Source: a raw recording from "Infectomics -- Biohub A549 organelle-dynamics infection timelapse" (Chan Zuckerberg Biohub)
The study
Live A549 human lung adenocarcinoma cells carrying fluorescent reporters are imaged over time by light-sheet fluorescence and label-free microscopy, with or without virus. With this marker the archive holds 45 dengue fields (MOI 5, five wells) and 9 uninfected fields (one well). Fields of one well can overlap, so they are not independent replicates.

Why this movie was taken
It is one recording of a collection following organelles and infection, and was not chosen for what it shows. Cells received dengue virus at MOI 5 before filming. Left: fluorescence; green = G3BP1 (cytosolic; gathers in stress granules), magenta = pAL40, a viral infection reporter. From general knowledge, not the record, such sensors are anchored in the endoplasmic reticulum and enter the nucleus once the viral protease cuts them. Right: label-free phase, one plane, same field. 67 frames, 30 min apart, about 5 to 38 h after infection; 0.227 µm per pixel. Frame 42 is empty (black); phase is missing in frames 17 and 27-40. Fluorescence is a projection that may not span the cells' depth, shown with gamma 0.7; the brightest parts can saturate. Bleaching, drift and focus are uncorrected.

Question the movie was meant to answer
Do the distributions of the infection reporter and G3BP1, and the cells' appearance, change over time after dengue virus is added, and if so when and in which cells?

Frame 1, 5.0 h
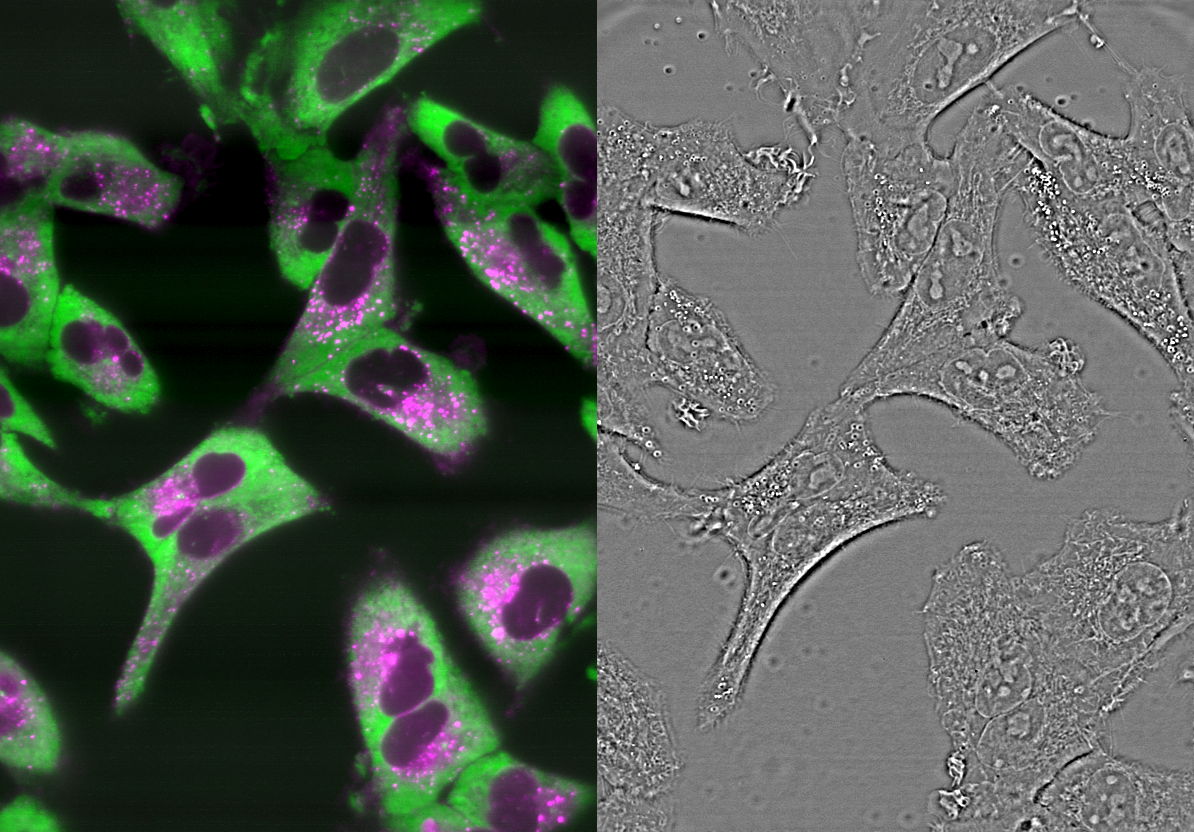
These A549 lung carcinoma cells were exposed to dengue virus about five hours ago, and the experiment asks which of them the virus takes over. From other work, dengue enters through endosomes and translates its RNA at the endoplasmic reticulum into one polyprotein, which the viral NS2B-NS3 protease and host proteases cut apart. If pAL40 works like similar sensors, that viral protease would free its fluorescent part to enter the nucleus. G3BP1 is an RNA-binding protein that condenses with stalled mRNAs into stress granules when translation initiation is blocked; flaviviruses often suppress this response.

At present neither readout shows a clear response. G3BP1 fills the cytoplasm smoothly, stays out of the nuclei and forms no obvious granules, so there is no sign of widespread stress-granule assembly. pAL40 is weak in the nuclei and concentrates in puncta clustered beside them, rather than in a clear ER network; these are possibly lysosomes or reporter aggregates, and should not be read as viral replication sites. The cells look viable: they are spread and attached, with distinct nucleoli, many vesicles and some ruffled edges. Several appear to have two or lobed nuclei. Virus may already be inside, but this frame cannot tell infected from uninfected cells.

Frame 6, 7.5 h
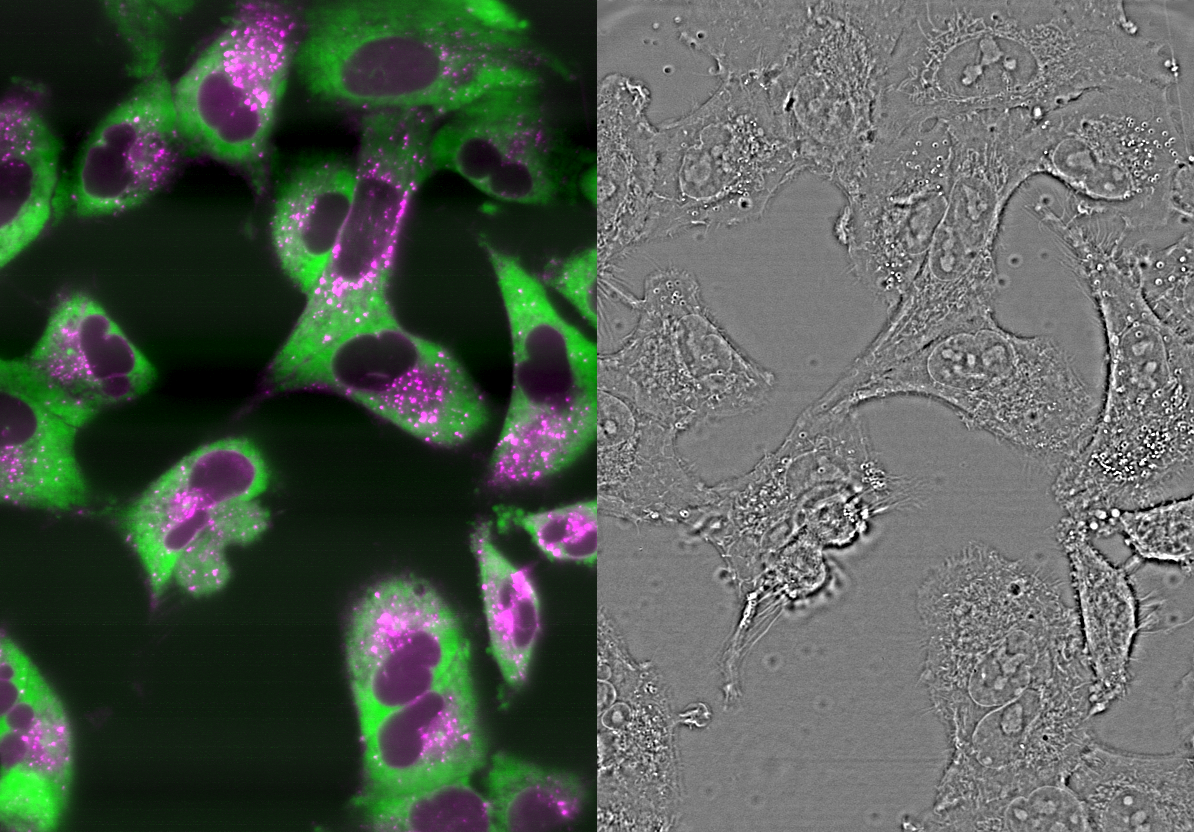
Dengue-exposed cells are still cycling: mitosis, not a visible infection response, is the main event here. A cell near the right edge drew in and became a ball tethered by retraction fibres at 7.0 h, with no distinct nucleus; by 7.5 h two small nucleated cells lie in its place, almost certainly its daughters. The lower of two joined cells left of centre lost its clear nuclear outline by 7.0 h and is now two rounded lobes with retraction fibres. It is probably dividing too, though blebbing death is not excluded until the lobes respread. Its neighbour kept its nuclei throughout, so these were probably two adjoining cells rather than one multinucleate cell.

pAL40 looks strong around and perhaps over the new daughters' nuclei, but compact shape and mixing during nuclear envelope breakdown could cause this without protease cleavage. Elsewhere it remains in puncta beside dim nuclei, and G3BP1 stays smooth, so neither reporter yet indicates infection.

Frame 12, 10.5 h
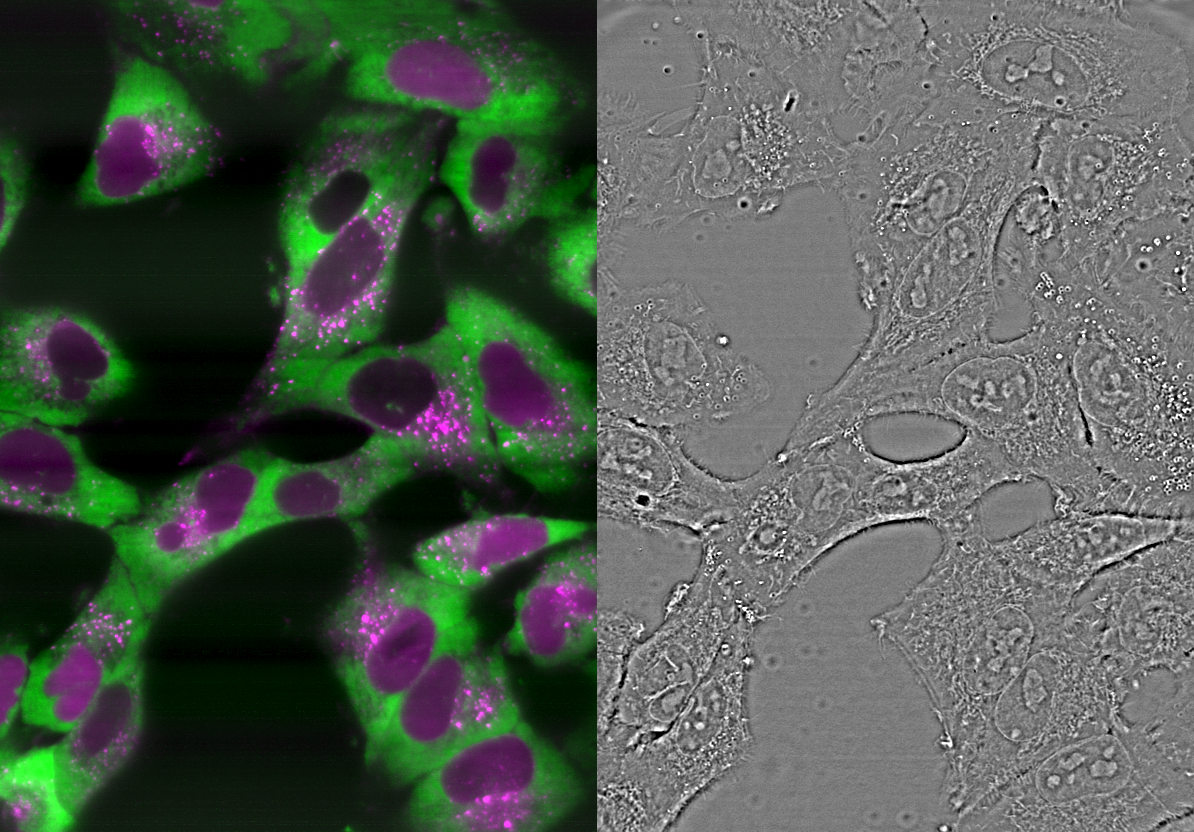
The two lobes left of centre were daughter cells, and respreading rules out blebbing death. By 8.0 h they have separated, and by 8.5 h each has a distinct nucleus. One crawls down to join the cells at lower left, while the other stays against its old neighbour and extends a protrusion that reaches the cells to its right by 10.5 h. Exposure to virus has not stopped division or migration here.

The newer change is a gradual rise of pAL40 inside many nuclei, clearest from about 9 h: in the large cell at the top, where it triples between 5 and 10.5 h, the upper-left cell, and the cell right of centre. This is what early viral protease cleavage would produce; a similar ER-anchored reporter turns nuclear from about 8 h after dengue infection but not in mock-infected cells (PMC9640912). The central cell, rich in puncta, keeps a dark nucleus, arguing against a uniform brightness change or reporter abundance alone. In the uninfected well nuclei stay darker than cytoplasm over the same hours, so slow leakage is an unlikely cause. The right-edge daughters also keep nuclear signal after spreading; uninfected daughters rebuild dark nuclei, so mitotic mixing alone probably does not explain it. G3BP1 remains smooth, with no evident stress granules.

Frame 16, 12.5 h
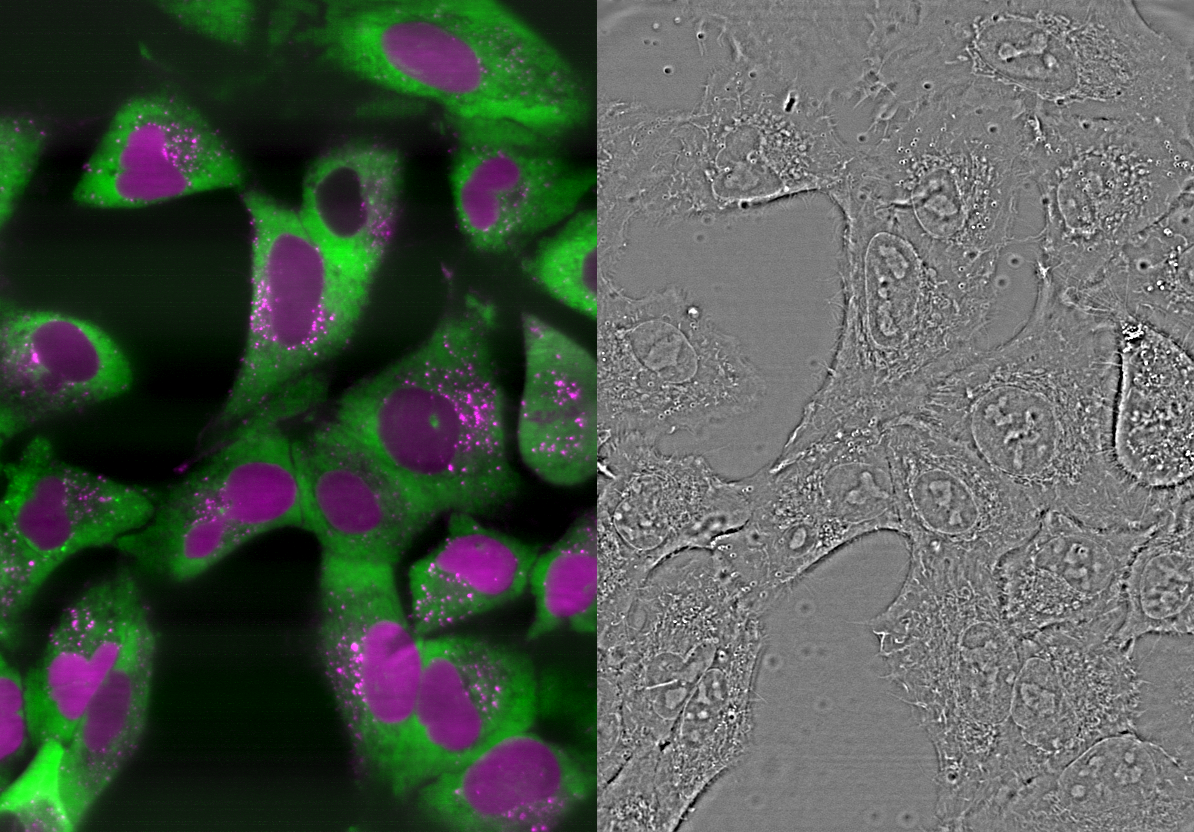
More cells now build up pAL40 in their nuclei, as expected if viral protease is accumulating at the ER and freeing the reporter. The rise is gradual, clearest in the large and small nuclei left of centre and the cell beside them. The central puncta-rich cell's nucleus, still dark at 10.5 h, brightens about threefold and no longer serves as my dark comparison. The upper cell of the touching pair above it now does: its nucleus stays dark while its neighbour's brightens, so the change is cell-specific. In the uninfected well nuclei remain darker than cytoplasm at this age, which argues against slow leakage, although differing expression or timing of infection could still set how fast each cell brightens.

Division continues in cells with nuclear pAL40. The cell right of centre contracts between 12.0 and 12.5 h, becoming refractile and losing its distinct nucleus as its diffuse pAL40 spreads through the cell, probably by nuclear envelope breakdown. The left-edge cell lacks a clear nucleus at 11.5 h and shows a smaller one by 12.0 h, possibly another division partly out of view. By 12.5 h this left-edge cell carries a few tiny G3BP1 foci, perhaps the first stress granules; elsewhere G3BP1 stays smooth.

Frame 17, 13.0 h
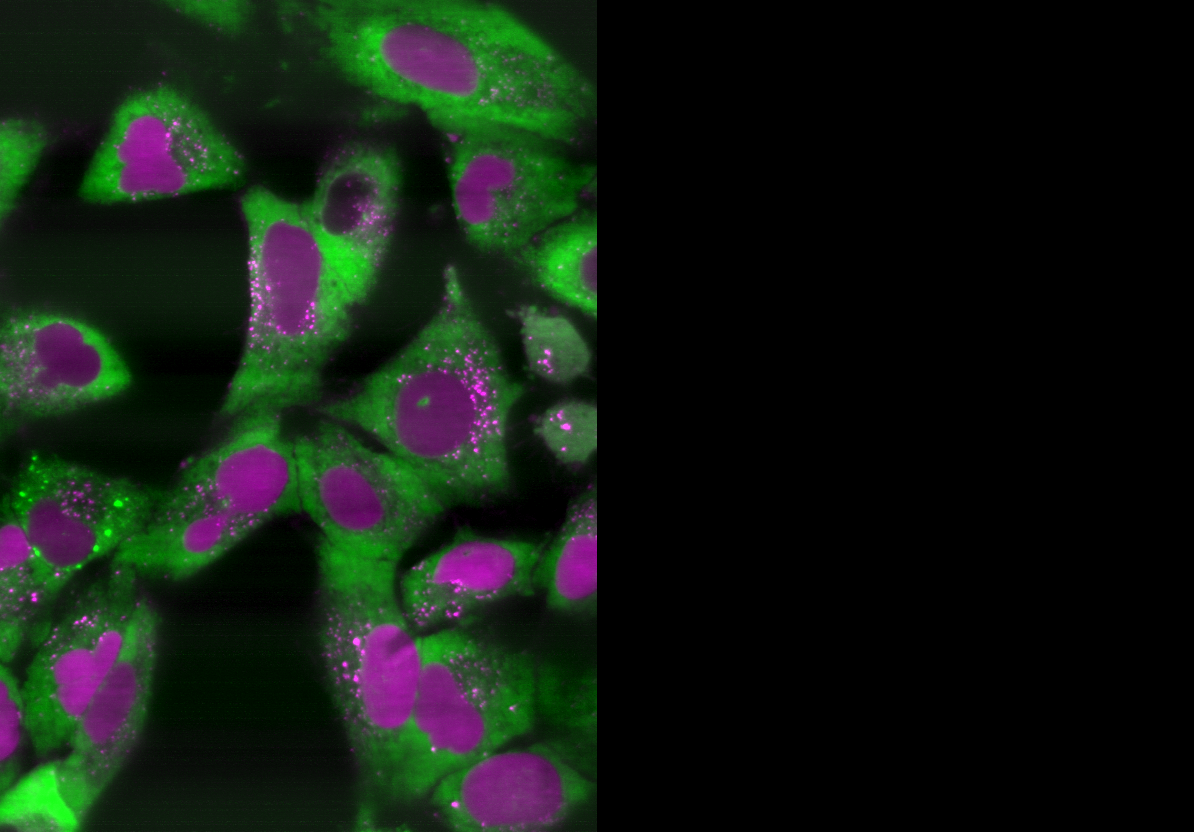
One cell at lower left is assembling what are probably stress granules, the first strong G3BP1 response in this field. Bright G3BP1 foci of mixed sizes now dot its cytoplasm, separate from most pAL40 puncta, while its diffuse G3BP1 looks dimmer, as expected if the protein is condensing with stalled mRNAs. Only a few tiny foci were present at 12.5 h, so assembly took about half an hour to become obvious. This appears to be the left-edge cell that regained a small nucleus at 12.0 h, so the response may begin within an hour of division. Viral double-stranded RNA could trigger it through PKR and eIF2α phosphorylation, but other stress could too. The cell's nuclear pAL40 is only moderate, and cells with brighter nuclei keep smooth G3BP1, so granules do not simply follow the reporter; viral suppression in those cells is one possible reason, since dengue inhibits granule assembly in other cells (PMC5225315).

The contracted cell at right has become two separate rounded bodies, each with diffuse pAL40 and puncta, which supports division. The upper touching cell's nucleus remains comparatively dark. Phase is missing here, so cell texture cannot be checked.

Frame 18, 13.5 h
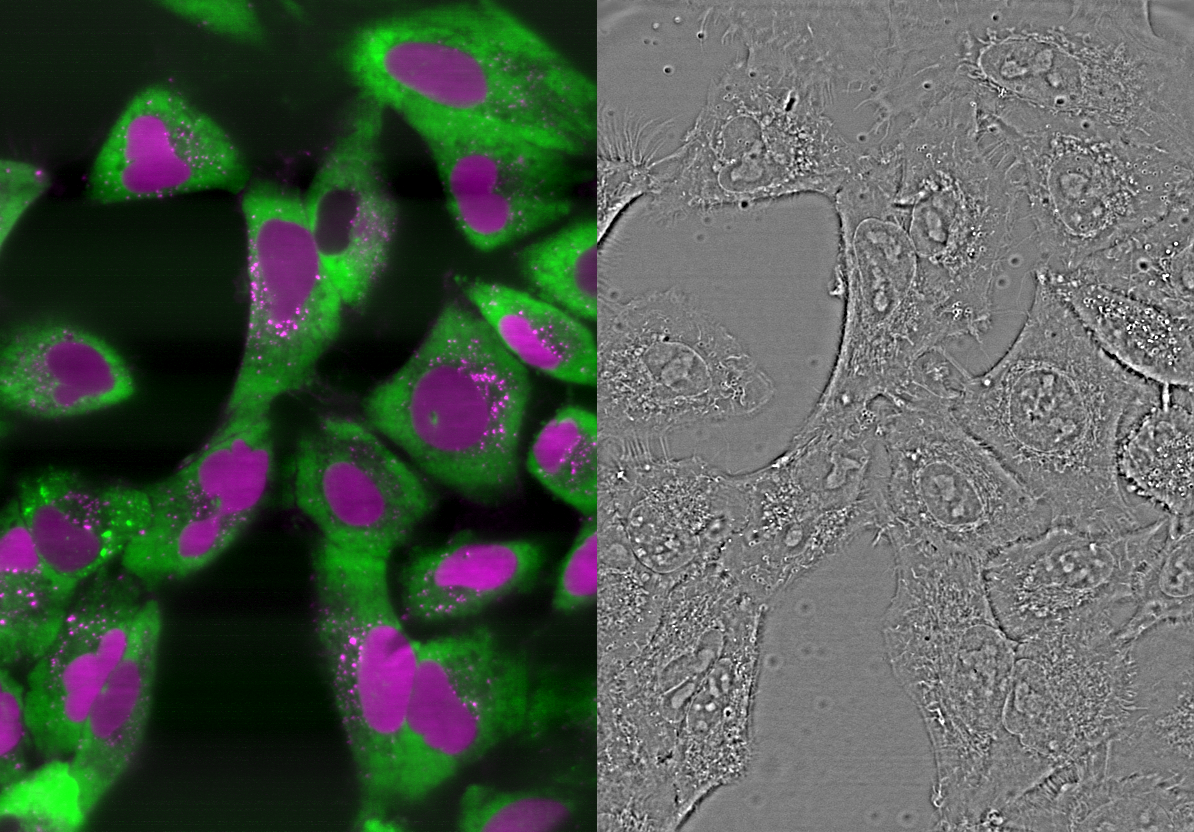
The dividing cell at right has produced two daughters that are rebuilding their nuclei. Within half an hour the pAL40 that was diffuse in both rounded bodies has gathered into a bright nucleus in each, while G3BP1 is excluded again. Recovery this fast suggests that the mother already held a soluble, import-competent reporter, now re-imported through the new envelopes; protease cleavage would explain such a pool, but this does not prove infection. Phase shows the upper daughter flattening and the lower still rounder, with a thin strand between them that is probably the cytokinetic bridge.

The lower-left cell keeps its G3BP1 foci, somewhat rearranged, so this is not a one-frame flicker. It remains spread, with a visible nucleus, so the probable stress granules are not accompanied by obvious death. No other cell has clearly joined it.

The upper touching cell extends upward, and its nucleus stays poor in pAL40 although phase shows it intact. It may be uninfected, or infected with too little protease so far.

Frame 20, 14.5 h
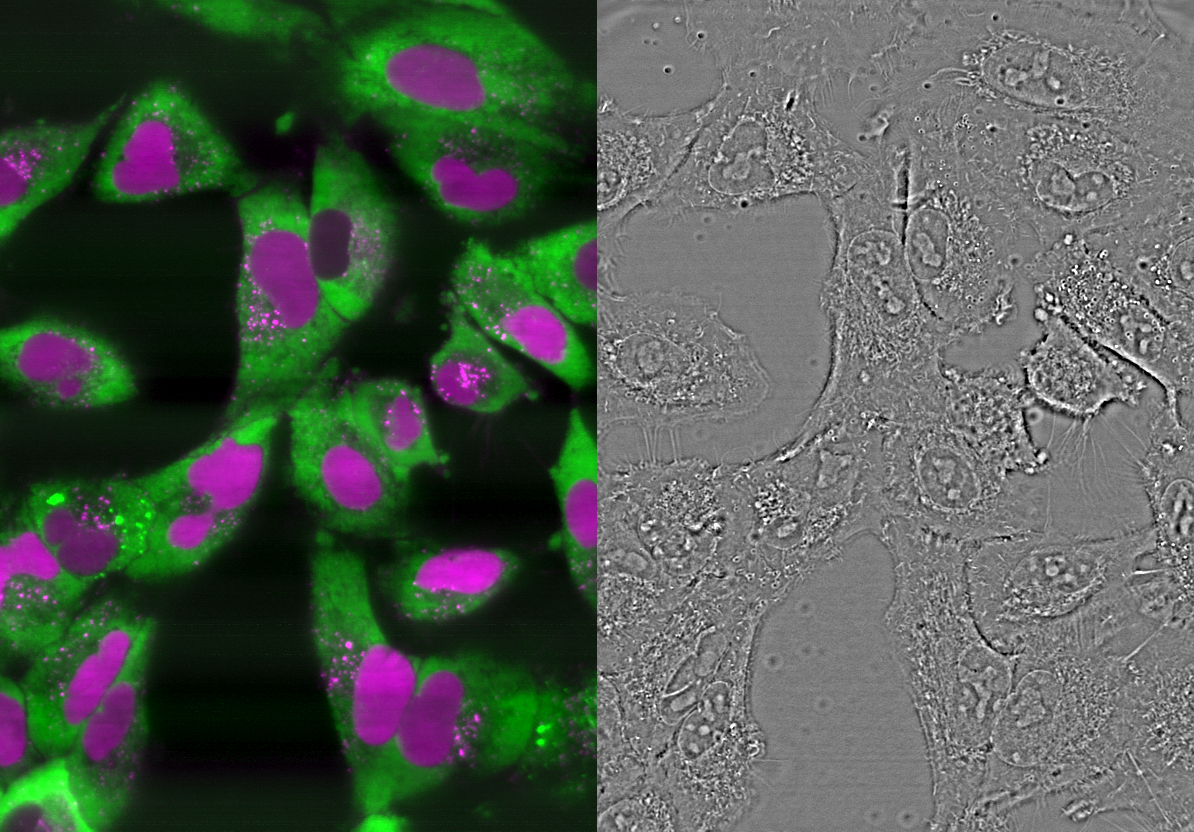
The puncta-rich cell right of centre has gone from spread interphase cell to two daughters within an hour. At 14.0 h it is a ball on retraction fibres, its nuclear pAL40 dispersed through the cell after envelope breakdown; a darker central patch is probably the chromosomes. By 14.5 h the daughters have moved apart and each has a nucleus with pAL40 again. They also inherit the puncta, clustered near or over both nuclei, so these bodies survive mitosis without dissolving. The earlier right-hand daughters have spread and separated. Nuclear pAL40 therefore still does not mark an arrested cell.

In the lower-left cell, G3BP1 foci have become fewer and larger, as expected if stress granules fuse, though some may have dissolved. A second site has appeared: small foci at 14.0 h become bright by 14.5 h near the lower right edge, though which cell owns them is unclear. Granule assembly remains rare. The upper touching cell's nucleus is still much dimmer than its neighbour's, but its pAL40 has begun to climb, roughly doubling since 13.5 h, so this cell now looks late rather than spared.

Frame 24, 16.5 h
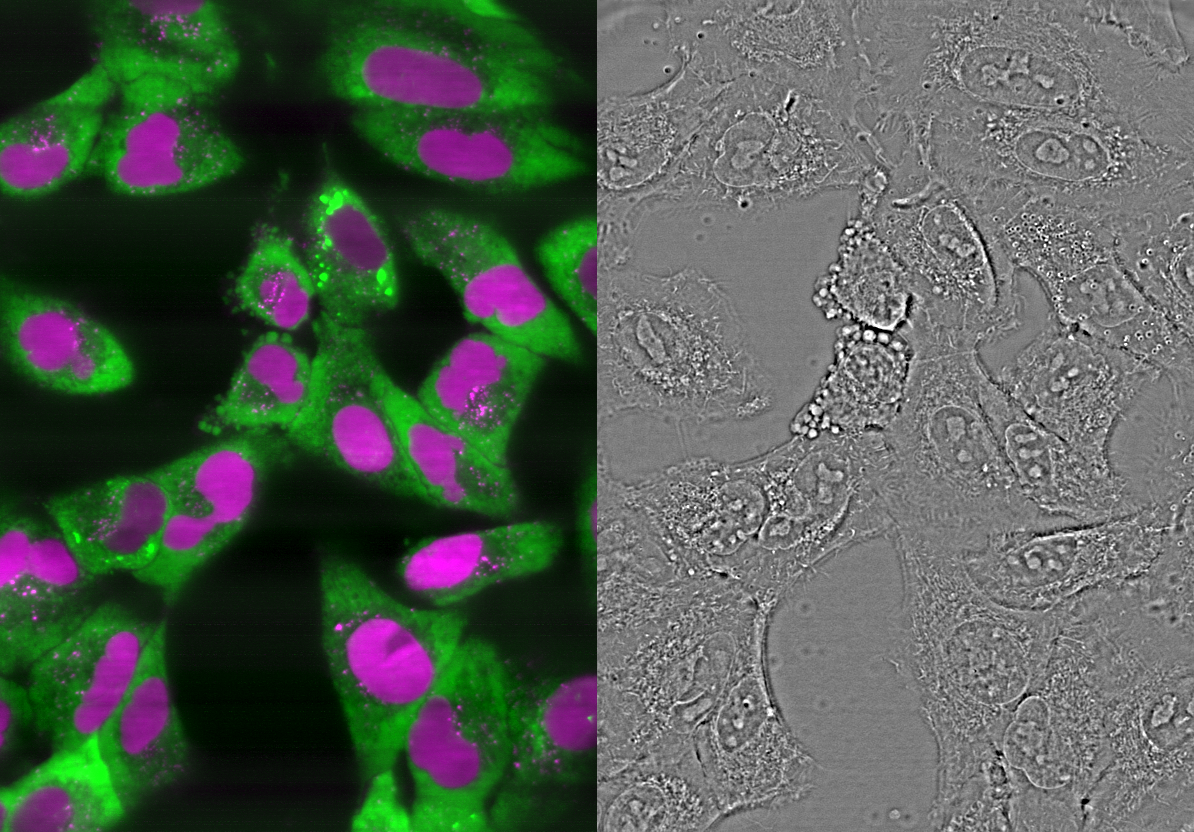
The upper touching cell, my dark-nucleus comparison, has now mounted a stress response. G3BP1 gathers into a few foci at 15.5 h, many by 16.0 h, then fewer, larger clumps by 16.5 h, probably through fusion. Its nuclear pAL40 was already climbing before the first foci and by 16.0 h is about five times its 12.5 h level, although still dim beside its neighbours. This makes my earlier "may be uninfected" reading less likely and puts the granules after the start of reporter release in this cell. Both clear granule-forming cells have among the dimmest nuclei. Perhaps they are at an early stage, sensing viral RNA before suppression takes hold, or stalled translation limits viral protease; two cells cannot decide. The lower-left cell's granules are now partly dispersed, and those at the lower right edge have dissolved or left view.

Its neighbour divides instead. At 15.5 h nuclear pAL40 spills into the cytoplasm while G3BP1 still looks excluded, suggesting that the envelope becomes leaky before it fully breaks down. It is a ball by 16.0 h and two blebbing daughters with pAL40-positive nuclei by 16.5 h. Respreading would confirm that they are healthy.

